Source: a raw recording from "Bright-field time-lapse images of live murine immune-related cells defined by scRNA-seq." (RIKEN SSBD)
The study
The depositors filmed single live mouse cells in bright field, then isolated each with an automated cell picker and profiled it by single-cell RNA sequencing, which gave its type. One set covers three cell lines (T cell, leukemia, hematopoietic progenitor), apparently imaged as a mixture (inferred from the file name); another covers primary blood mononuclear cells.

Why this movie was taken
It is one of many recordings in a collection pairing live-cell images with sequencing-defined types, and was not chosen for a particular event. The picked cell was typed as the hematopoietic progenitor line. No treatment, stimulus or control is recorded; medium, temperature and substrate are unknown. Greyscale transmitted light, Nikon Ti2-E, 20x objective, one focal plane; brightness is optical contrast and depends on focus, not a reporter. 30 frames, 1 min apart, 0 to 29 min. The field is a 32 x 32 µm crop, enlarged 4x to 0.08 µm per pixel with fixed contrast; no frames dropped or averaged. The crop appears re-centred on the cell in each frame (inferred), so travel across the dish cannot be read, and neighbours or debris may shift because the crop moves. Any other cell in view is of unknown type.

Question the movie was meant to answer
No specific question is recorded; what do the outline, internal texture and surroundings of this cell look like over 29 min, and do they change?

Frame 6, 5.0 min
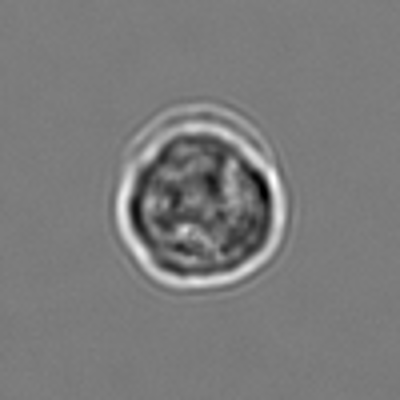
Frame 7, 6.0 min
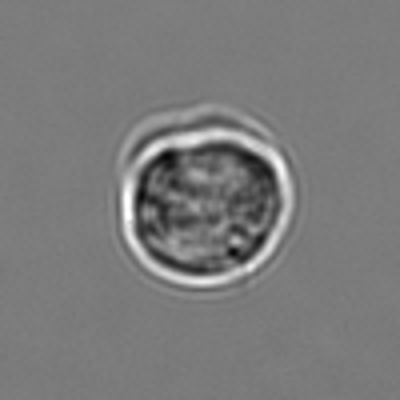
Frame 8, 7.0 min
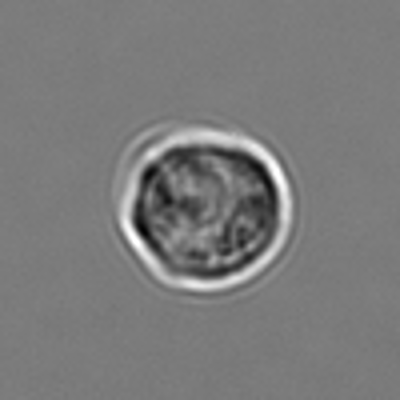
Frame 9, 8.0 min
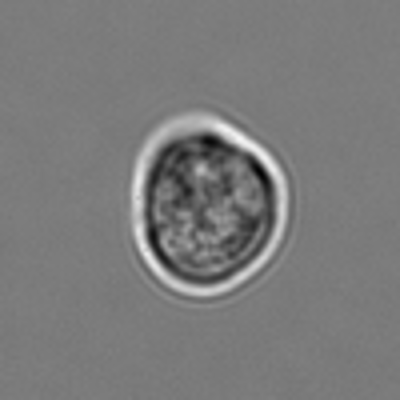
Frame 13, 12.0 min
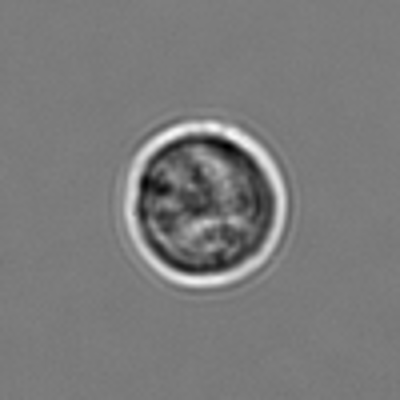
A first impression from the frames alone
The crescent and the opposite inner line look like one shifted copy of the cell's outline, so the veil or bleb reading needs testing. Seen: in several frames (11, 20, 24, 25 and 27 min) a faint outer arc on one side is matched by a curved line about 1 to 1.5 µm inside the margin on the other. When the crescent moves to another flank at 25 min, the inner line is again roughly opposite. At 6 min the notch in the crescent lies over a dent in the body margin, as if one edge repeated the other. Inference: a second outline of similar size, displaced by about 1 to 1.5 µm, explains both lines at once, whereas a bleb or veil explains only the outer one. The second outline could be a hidden neighbour, or the same cell recorded at two positions (movement during exposure, blended exposures, projection of focal planes). No averaging was done for this crop, but the upstream acquisition is not described. A leaning cell or off-centre nucleus remains possible. Against a simple copy, inner lines also appear without a crescent (22 and 29 min) and some facets do not match the arc above them. This could overturn the main reading of the movie.

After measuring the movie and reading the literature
A doubled cell image, clear only at the start
At the start of this film one blood progenitor cell looks like two shifted pictures of itself added together, and the faint crescent seen later may be a weaker version of the same imaging artefact, although the tests on those later frames do not settle it.

The question is whether the pale crescent on this rounded progenitor cell is membrane or a second picture of the cell. The answer depends on the time.

At the start it is most likely a second picture. Frame 1 of 30, which the first reader left out, holds two complete outlines crossing each other about 4 um apart. Where an outline stands alone its rim measures 48-77 grey levels; where the outlines cross, 106 and 123, as in an undoubled frame. Granules in each crescent recur in the central overlap at about the rim offset, better than all nine same-frame controls on each side, although by a small margin. Blending a later frame with itself resembles it. At 1 min the offset has fallen to 2 um.

For later crescents the case is weaker, and two tests went against it. The curved line inside the opposite margin does beat the flanks in 14 of 15 crescent frames, with closely similar gaps. But it also beats them in 10 of 13 frames without a crescent, and its strength does not differ between the groups (p=0.25). The rim beneath the crescent is dimmer than the flanks in 14 of 15 frames, but the ratios overlap frames without a crescent, and simple addition of a copy gives overlapping values. Arc plus rim also exceed one normal rim in 12 of 15 frames. A diffraction ring at 1.3 um contributes to the faintest arcs. So doubling is a little better than even here; a real thin cap or an enhanced ring remains possible.

One of five other movies, plate6_90, is plainly doubled sideways, with bumps repeated on the margin and a cepstral peak of 0.30 against 0.02-0.07 elsewhere. Its antipode test alone was not significant (12/15, p=0.11). The doubling thus concerns two movies, not the dataset.

The cause is untested. Averaging or projection of exposures or planes upstream could have produced it; cropping, enlargement and the one fixed contrast could not. Movement between merged exposures fits the unequal outlines of frame 1, whose mutual offset varies from 32 to 59 px. Tilted illumination shifts defocused features (PMC11831467), but should give identical outlines and blurred rims, and the rims are as narrow as usual. A hidden second cell would explain the different shapes, but not the weak unpaired rims or matching granules. The record states one plane and no averaging of the crop, and says nothing of earlier steps.

Nothing biological is claimed. Frames 1 and 2 here, and plate6_90, should not be used to measure outline or texture without the raw exposures.

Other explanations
(a) One exposure split by tilted or two-angle light: about 25% given doubling. For: consistent direction; known effect (PMC11831467). Against: such a split should give identical outlines at one instant, but frame 1 offsets range 43-51 and 32-59 px, and its rims are no wider (0.71-0.74 um) than in undoubled frames (0.74-0.91 um), where a 4 um split needs marked defocus. (b) Second real cell over or under: about 10% for frame 1, 5% later. For: the outlines differ in shape. Against: weak unpaired rims, granule match, and it would have to vanish almost exactly behind its neighbour by 2 min. (c) Real thin cap, bleb or lamella: about 25% for the late arcs, under 5% for frame 1. For: the inner line and rim dimming are not specific to arc frames. Against: paired gaps. (d) Strengthened diffraction ring with an off-centre or leaning cell: about 15-20% for the faintest late arcs (gap 1.32-1.40 um). For: gap equals the ring spacing. Against: arc is 2-4 times the normal ring and one-sided. (e) Blending of successive 1-min frames in the video file: about 3%. The upper crescent of frame 1 matches frames 2-4 at only 0.06-0.40, but the lower matches frame 2 at 0.69.

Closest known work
Nearest paper opened: PMC11831467 (passages read). Bright-field images under two complementary oblique illuminations shift laterally with defocus, slope about 0.78 at +/-45 deg. Same: paired displaced images of one cell. Differs: deliberate, with two separate images. PMC11520405 (opened by keyword): focus loss in label-free time-lapse; no passage on double images. PMC11355451 (abstract only): stage relocation causes offset and jitter between frames, not doubling within one. PMC9259686 (abstract only): segmenting artefacts in bright-field images; not checked for doubles. Left as new: only a data-quality note on two movies of this dataset; no biology.

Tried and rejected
Sparse (L1/L2) echo deconvolution: uninformative, locked to about 1 um in every movie. Per-frame cepstra after frame 2 of main: mostly near 1 um, mean peak 0.05, comparable to controls 0.02-0.07. First granule boxes overlapped the rim. Thresholded rim sum partly selects its own answer; replaced by an unselected comparison, which weakened the claim. Antipode test in non-arc frames came out against specificity; its extension to other movies gave only plate1_46 (difference 2, positive in 19/30) before the script failed. Positive control for granules: 0.67-0.93 upper, 0.34-0.68 lower, so the lower test is noisy. Dark single pixel in plate6_90 frame 22: clipped, no usable test. Not possible here: raw exposures, stage log, uncropped field, membrane dye, a sixth movie.

